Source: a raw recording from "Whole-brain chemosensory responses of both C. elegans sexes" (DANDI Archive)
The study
The authors hold adult C. elegans hermaphrodites and males in a microfluidic chip, flow food, pheromone, odour, salt, osmotic and toxic cues past the nose in random order (15 s each, then 45 s of buffer), and compare chemosensory responses across the brain between the sexes.

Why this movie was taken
It is one recording of many in that collection, not chosen for what it shows. One adult hermaphrodite (20220630_h3; NeuroPAL strain with GCaMP6s in all neuronal nuclei) is folded in a U-shaped trap. Left panel: whole field, head on the right with nose up, tail on the left, mid-body out of view; green is GCaMP6s (brighter means more calcium), magenta a calcium-insensitive red marker of neuronal nuclei. Small specks along the body can be gut autofluorescence. Right panel: the same head enlarged 2x, GCaMP6s alone in gray. E. coli OP50 supernatant (food) flows from 15.0 to 30.1 s, its first presentation in the recording; buffer flows before and after. 160 frames cover 0 to 59.77 s, about 0.38 s apart; left-panel pixels are 0.4 µm. Each frame is a maximum projection of 23 smoothed planes, so nuclei at different depths can overlap. Contrast is fixed; motion and bleaching are uncorrected.

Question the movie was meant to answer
Does calcium in head or tail neurons change around the food stimulus, and if so where and when?

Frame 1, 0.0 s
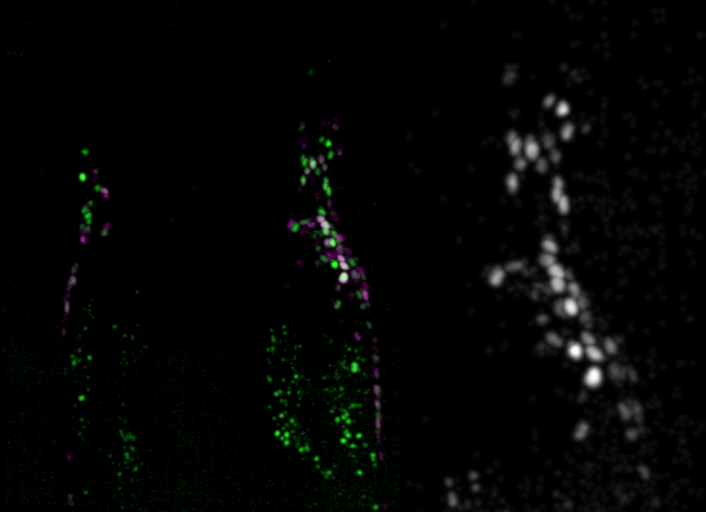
An adult hermaphrodite's nervous system is at rest in buffer, 15 s before its first food pulse. Its 302 neurons gather mostly in ganglia around the pharynx, with a smaller set in the tail. Amphid sensory neurons keep their cell bodies in the head and send dendrites to ciliated endings at the nose. Dissolved cues bind receptors there, and the resulting calcium changes pass through synapses in the nerve ring to interneurons and motor neurons. Some cells, such as AWA, are known to be excited by food-related odours, while AWC is inhibited and then fires on removal. The tail's phasmid neurons also sense chemicals. The recording asks which cells respond to OP50 supernatant, at onset or at removal.

Nuclei form a group near the nose, probably anterior-ganglion and pharyngeal neurons, then a dense band farther back that fits the lateral and ventral ganglia. A file along the outer edge of the body is probably the ventral cord, and the tail ganglia form a separate cluster. The granules filling the mid-body are probably gut autofluorescence. GCaMP6s is already bright in a few nuclei at the rear of the head ganglia, but one frame cannot separate high resting calcium from strong expression, so this is only the baseline.

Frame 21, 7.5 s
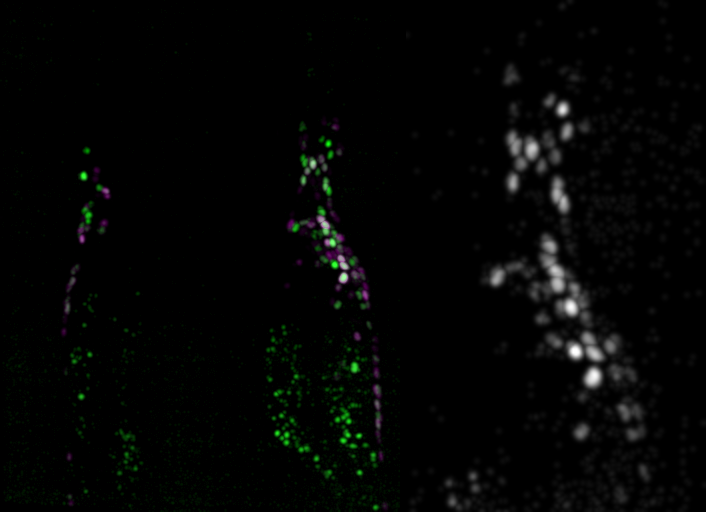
The nervous system stays near its resting state through the first half of the buffer period, with no clear calcium transient in the head or tail ganglia. The same few nuclei at the rear of the head ganglia remain the brightest in GCaMP6s for all 7.5 s. This steadiness suggests sustained calcium or strong reporter expression rather than a brief burst caught at the start, though it cannot tell those two apart.

A few faint nuclei behind and beside the dense band, probably near the front of the ventral cord, look slightly rearranged, and the tail cluster shifts by a fraction of a nucleus. Small body movements in the trap probably explain both, because overlapping nuclei at different depths change apparent shape and brightness when the tissue shifts. Spontaneous activity in dim cells is not excluded. This quiet stretch sets the reference for food: a response should stand out from these small fluctuations.

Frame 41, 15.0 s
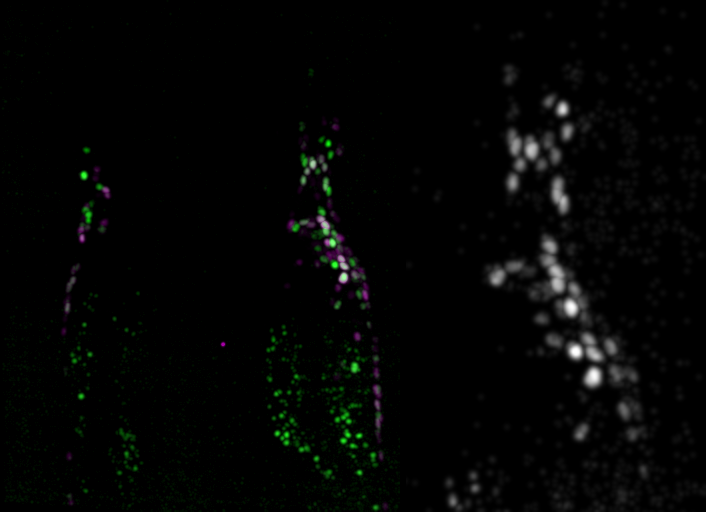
The nervous system reaches the food switch still close to its resting state: no strong transient appears in the head or tail ganglia, and the brightest nuclei at the rear of the head hold their GCaMP6s level. Those cells have now stayed steady for 15 s, so they cannot be counted as food responders on brightness alone.

One dim nucleus brightens modestly by 15.0 s. It lies in the short row projecting from the dense band on the side away from the presumed ventral cord, so it may belong to the dorsal ganglion. Slow spontaneous calcium entry could explain this, but neighbouring dim nuclei and those near the front of the cord also change outline, so slight tissue movement or overlap is equally plausible. Food is only just switching on, so changes already under way cannot be attributed to it. This cell's drift needs to be remembered when judging later rises.

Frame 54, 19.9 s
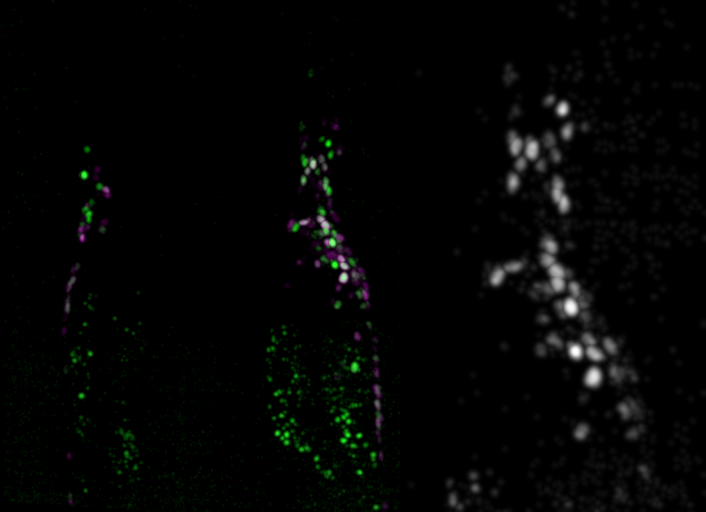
Two neurons in the head raise their GCaMP6s during the first 5 s of food, while most of the nervous system stays near baseline. The inner nucleus of the presumed dorsal row, already drifting up just before the switch, reaches about twice its early level by 19.9 s, while its outer neighbour stays flat. A dim nucleus at the rear of the head ganglia, on the side of the steady bright cell away from the presumed ventral cord, becomes distinct by about 17.3 s and is almost threefold brighter by 19.9 s. Its timing fits a response relayed from amphid sensory neurons, or a sensory response itself, but position alone does not identify either cell, and the dorsal rise began slightly too early to be credited to food.

The red marker rises even more in both nuclei, though it should ignore calcium. A depth shift, or mixing or exchange of the two signals, could explain that. The head slides sideways by only about 0.1 µm as the flow switches, so simple lateral drift does not. The rearmost bright cell is slightly lower than before food, and the tail ganglia show no clear transient.

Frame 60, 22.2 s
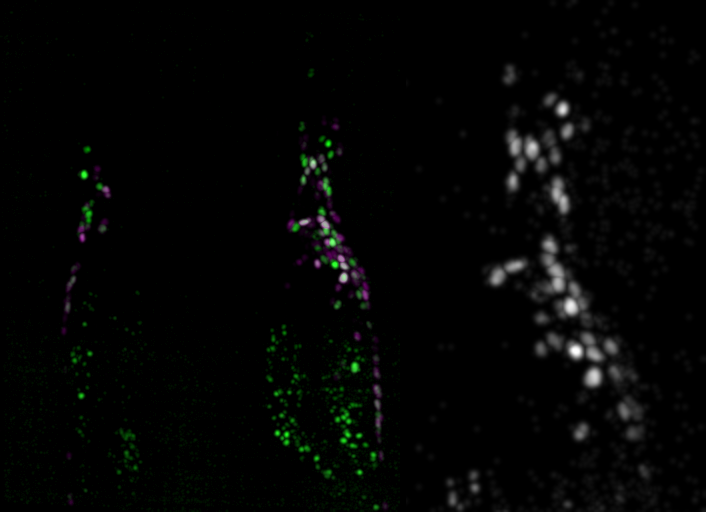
The head network is now changing in two opposite directions, about 7 s into the food pulse. The inner dorsal nucleus climbs to about 2.6 times its early GCaMP6s level and the candidate responder at the rear of the head to more than fourfold. Over the same few seconds a set of bright neurons begins to fall: the rearmost bright cell, two nuclei just in front of it toward the ventral side, and two in the front part of the dense band are all about 15 to 20% below their level before food. Opposed changes in scattered cells fit a switch between network states, as between the reversal-linked AVA and forward-linked RME groups in other work (PMC13661047), better than one part of the head brightening alone.

The outer dorsal nucleus and the brightest rear cell hold their levels, which argues against movement or bleaching of the whole head, although the brightest cell sits at the top of the display range and could hide changes. The dorsal rise still began slightly before food. One tail neuron may be starting to brighten.

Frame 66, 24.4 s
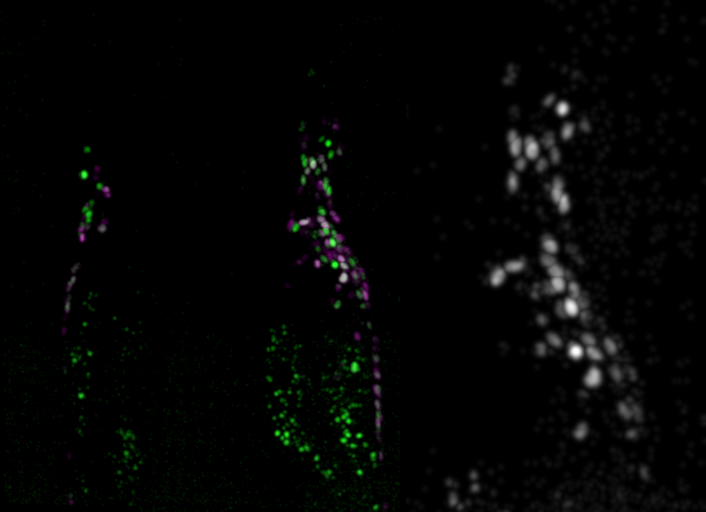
The network moves further from its resting state 9 s into the food pulse. The falling group, which includes the rearmost bright cell, its two ventral neighbours and two nuclei in the front part of the dense band, is now about a third below its early GCaMP6s level. The inner dorsal nucleus tops out near 24 s at about 2.6 times baseline, and the candidate responder peaks about now at roughly fivefold. Calcium leaving one set of cells while others are at their highest fits a coordinated change of state better than separate fluctuations.

New cells are joining. A faint pair beside the front of the dense band, on the presumed ventral side, starts to appear, nuclei near the front of the ventral cord begin to brighten, and one neuron in the tail ganglia is about 50% above baseline. Participation of cord and tail suggests a motor-related state, though no cell is identified. The brightest rear cell and the outer dorsal nucleus still hold. The red marker has risen in the rising nuclei too, so these changes cannot be read as calcium with full confidence.

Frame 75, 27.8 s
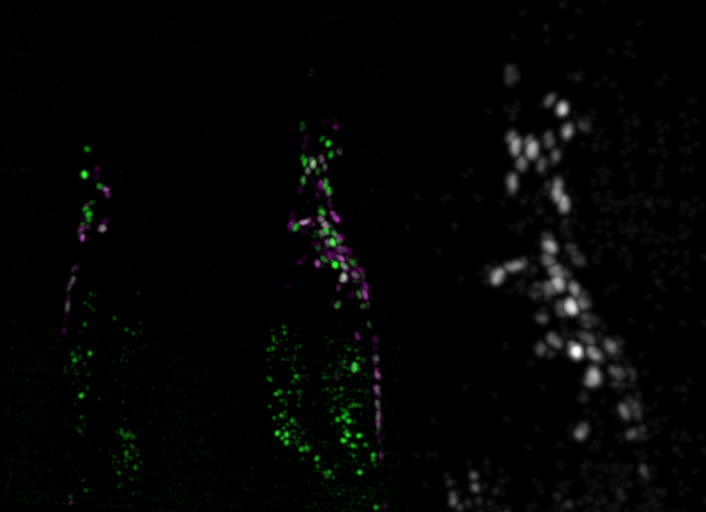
The opposed changes deepen and spread along the body almost 13 s into the food pulse. The rearmost bright cell and its partners in the falling group are down to 54 to 60% of their early GCaMP6s level. The faint pair beside the front of the dense band, almost invisible before food, is now clear. A row of nuclei at the front of the ventral cord has brightened, one of them to more than twice its baseline, and one tail neuron has doubled. Motor neurons in the cord changing together with head and tail cells would fit a switch of motor state.

The early risers are no longer leading. The candidate responder has already dropped by about a fifth from its peak although food is still flowing, as an adapting response or a transient would, and the inner dorsal nucleus has eased slightly while staying above twice baseline. Cells inhibited by food, as AWC is by attractive odours in other work, would also fall during food, but a decline shared by several scattered cells is probably a network effect.

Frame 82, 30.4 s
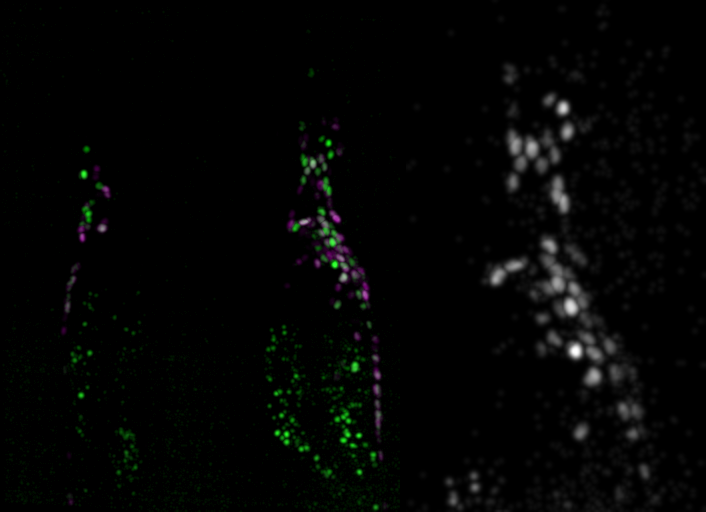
The nervous system leaves the food pulse in a different state from the one in which it entered. The falling group at the rear of the head and in the front part of the dense band is at about half its early GCaMP6s level. The inner dorsal nucleus is still more than twice baseline, the pair beside the front of the dense band is bright, and nuclei of the anterior ventral cord and one tail neuron are at two to three times baseline or near it. The candidate responder is fading but remains about threefold above its level before food.

Buffer returned only about 0.3 s earlier, too short for fluid exchange, transduction and GCaMP6s kinetics, so this is the end of the food period rather than a removal response. The changes built up gradually over 10 to 15 s, slower than a sharp sensory onset and more like command or motor neurons, which take tens of seconds to peak after bacterial stimuli in other work (PMC13661047). The red marker changes in the same direction in these nuclei, so depth shifts or mixed signals remain possible.

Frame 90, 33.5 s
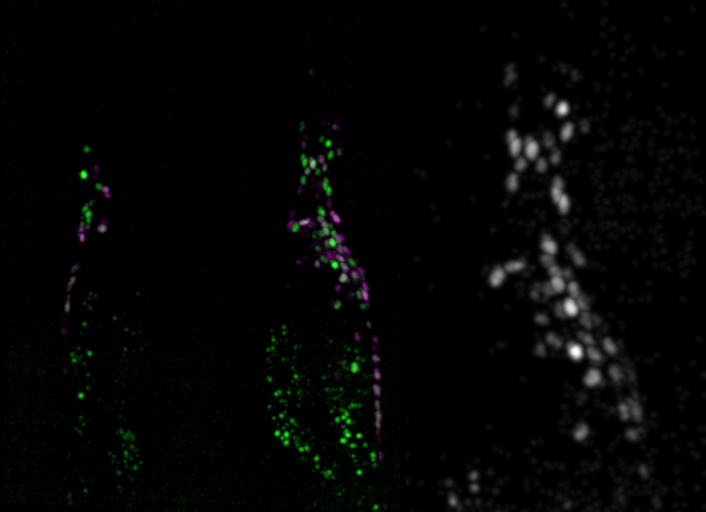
Removing food does not abruptly reverse the network in the first 3.4 s, and no sharp OFF burst appears. The trends that began during food simply continue. The falling group reaches 42 to 48% of its early GCaMP6s level, while the pair beside the front of the dense band and nuclei at the front of the ventral cord brighten further. The inner dorsal nucleus and the tail neuron remain at about twice baseline. AWC and similar OFF cells, in other work, often fire within seconds of odour removal; here such a response is absent, too weak, or hidden by overlapping nuclei.

The candidate responder falls from about 3.4 to 2.7 times baseline. Calcium clearance after food could contribute, but its decline started several seconds before removal, so the switch cannot be its only cause. A state that outlasts its stimulus points to network dynamics rather than direct sensory drive. The head moves sideways by only about 0.1 µm as buffer returns, so lateral movement does not produce these changes.

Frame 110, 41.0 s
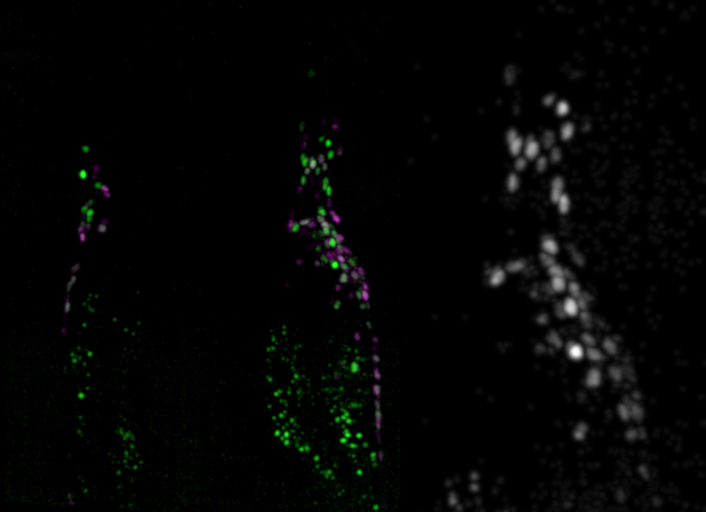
The network reaches its turning point 8 to 11 s after food leaves. The rearmost bright cell bottoms out near 39 s at about 40% of its early GCaMP6s level, with its two ventral neighbours near their own lows. The two falling nuclei in the front part of the dense band then turn first, already climbing by 41.0 s. In the opposite direction, the pair beside the front of the dense band peaks at about 37 to 38 s and drops by roughly 40% by 41.0 s, and the inner dorsal nucleus slides from about 2 to 1.5 times baseline. Reversal in both groups within a few seconds strengthens the idea of one network state ending.

The candidate responder continues down to about 1.7 times baseline. The tail neuron holds near twice baseline until about 38 s and then falls. The tail also jerks by roughly 0.4 µm at 39.5 s, so the animal makes a small movement just as the state ends; that could be its motor output, but movement could also distort the dimmer signals.

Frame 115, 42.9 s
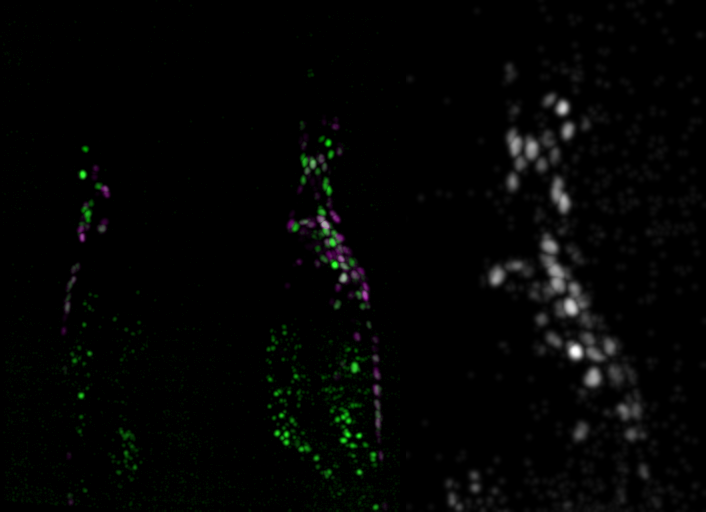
The falling group is recovering while its opponents fade, almost 13 s after food leaves. The two nuclei in the front part of the dense band lead, back to about 75 to 80% of their early GCaMP6s level by 42.9 s. The rearmost bright cell follows from its low of about 40% to just over 50%, with at least one of its ventral neighbours rising less. Over the same two seconds the pair beside the front of the dense band loses more than half of its remaining signal, and the inner dorsal nucleus and the tail neuron drop to about 1.3 times baseline.

This is therefore a recovery shared by several cells rather than the late activation of one neuron. It comes late for a direct OFF response, which in AWC usually starts within seconds of odour removal; a network state running its course is more likely, although a slow effect of removal cannot be excluded in one trial. The candidate responder is almost back to baseline. The brightest steady cell keeps its place and level, so the head has not moved as a whole.

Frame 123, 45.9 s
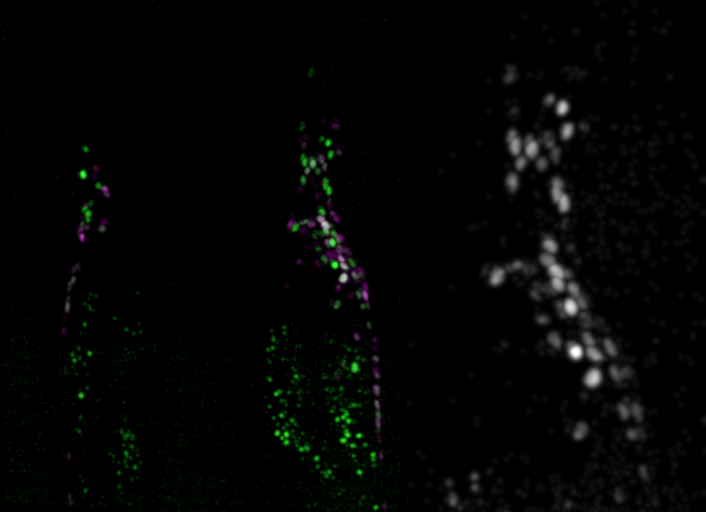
The return to the earlier state is nearly complete in part of the network almost 16 s after food leaves. The two nuclei in the front part of the dense band are at about 84 and 96% of their early GCaMP6s level. The rearmost bright cell and its two ventral neighbours, slower to turn, have climbed to about 70%, so the group recovers in sequence, front cells several seconds ahead of rear cells. Different inputs or different calcium clearance could set that order.

The opposing cells have mostly switched off. The pair beside the front of the dense band is faint again, the inner dorsal nucleus is within about 15% of baseline, the candidate responder has sunk to its dim starting level, and the tail neuron is only slightly raised. A ramp over several seconds in many cells fits interneurons or motor neurons changing network state better than a brief sensory OFF burst, though the cells are unidentified and food has been presented only once. The red marker recovers in the same cells, so shared depth changes are still not ruled out.

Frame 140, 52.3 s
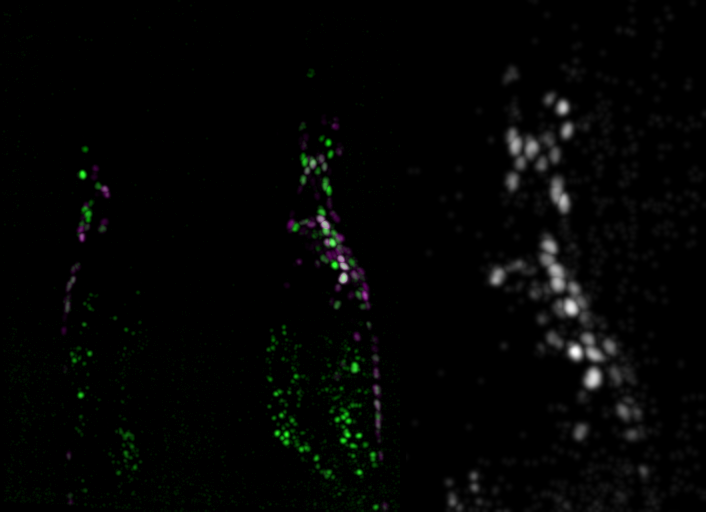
The head network settles back into its state from before food, 22 s after removal. The rearmost bright cell rises more slowly now, to about 83% of its early GCaMP6s level, and its two ventral neighbours reach about 90%, while the front nuclei of the group hold near theirs. The shortfall may be bleaching or incomplete recovery. Sustained high signal in these cells before food and again now fits a default state that was interrupted for about 20 s, rather than a late response to removal.

The opposing cells stay off: the inner dorsal nucleus and the tail neuron are at baseline, the pair beside the front of the dense band has disappeared, and the candidate responder is slightly below its starting level. Nuclei near the front of the ventral cord have faded as well, completing the reversal seen in the head. The brightest steady cell does not change, as far as its saturated display can show.

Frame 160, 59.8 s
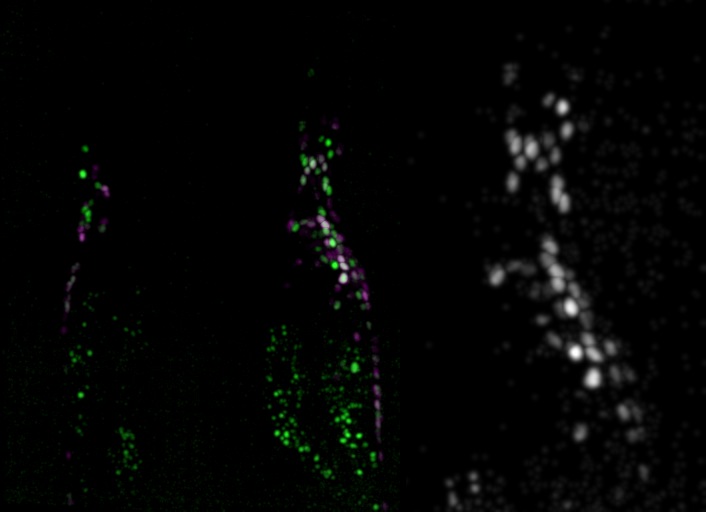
The nervous system ends the recording much as it began, almost 30 s after food leaves. The rearmost bright cell holds at about 84% of its early GCaMP6s level, its ventral neighbours edge up to about 94%, and the inner dorsal nucleus, the pair beside the dense band, the candidate responder and the tail neuron all remain near or below their levels before food. No new event appears after 52.3 s, which suggests that this state is stable in buffer.

Across this one trial, a set of bright head neurons went down and came back, while a smaller set in the head, ventral cord and tail went up and came back. Both excursions grew mainly during food and outlasted it by about 10 s. That timing is compatible with food tipping the network, but the dorsal rise began just before the switch and similar states occur spontaneously in other work. The red marker shared the changes, so repeated trials and depth tracking are needed before calling them food-evoked calcium. No sharp onset or OFF burst is seen.

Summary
Amphid and phasmid sensory neurons convert dissolved cues into calcium signals, and synapses pass these to interneurons and motor neurons that switch between longer-lasting states. Here the head starts with several bright neurons at the rear of the ganglia and in the front part of the dense band. From about 20 s, five or more of these lose GCaMP6s together, reach about 40% of their early level at 36 to 39 s and recover after about 41 s, front cells before rear ones. Another set does the opposite. The inner dorsal nucleus (about 2.6-fold, peak near 24 s) and the candidate responder (about fivefold, peak near 25 s) rise first; a pair beside the front of the dense band, anterior ventral-cord nuclei and one tail neuron follow, and all are back near baseline by about 52 s. The brightest cell stays put, though its display is saturated. One caution matters: the marker described as calcium-insensitive changes in the same nuclei and direction, often more strongly, and in a few nuclei where GCaMP6s is nearly flat. The head shifts sideways by only about 0.1 to 0.2 µm and most gut granules stay within about 20%, so simple movement is an incomplete explanation. Depth shifts remain possible, as does exchange or mixing of the two channels.

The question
Probably yes, with that caution. GCaMP6s changes around food in about ten head neurons, anterior ventral-cord nuclei and one tail neuron, mostly between 15 and 45 s. Two head cells rise within 2 to 5 s of the switch, although the dorsal one starts about 1 s before it. The larger opposed changes begin 5 to 8 s into food, continue after removal and reverse about 10 s later. In one buffer-control worm only about three nuclei changed as much in both channels, against about sixteen here. Whether food causes the changes stays open, because this is a single trial and such states also switch spontaneously. No sharp onset or OFF burst is visible, and the cells are unidentified.

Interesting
1. The two sets resemble opposing motor states: in other work AVA command neurons and RME motor neurons are anticorrelated, long-lasting and only weakly tied to bacterial onset (PMC13661047). Involvement of cord and tail supports this. The opposition is well supported; the identities and the calcium reading are less certain. NeuroPAL identification, with correlations across repeated food and buffer trials, would test it.

2. The candidate responder rises a few seconds before the large switch and starts to fade while food still flows. It could be a sensory or first-layer cell that adapts and tips the network, or merely an early member of the state. Confidence is low to moderate. Repeated pulses of different lengths, and synaptic-release mutants such as unc-13, would show whether its rise is direct.

3. The marker should not follow calcium, yet it does what a calcium sensor would. Tracking each nucleus in 3D in both raw channels, and checking the channel order, would decide between movement and real activity. In other work any fluctuation of an activity-independent channel is treated as motion or noise (PMC9518861), so this check decides how far the reading above can be trusted.

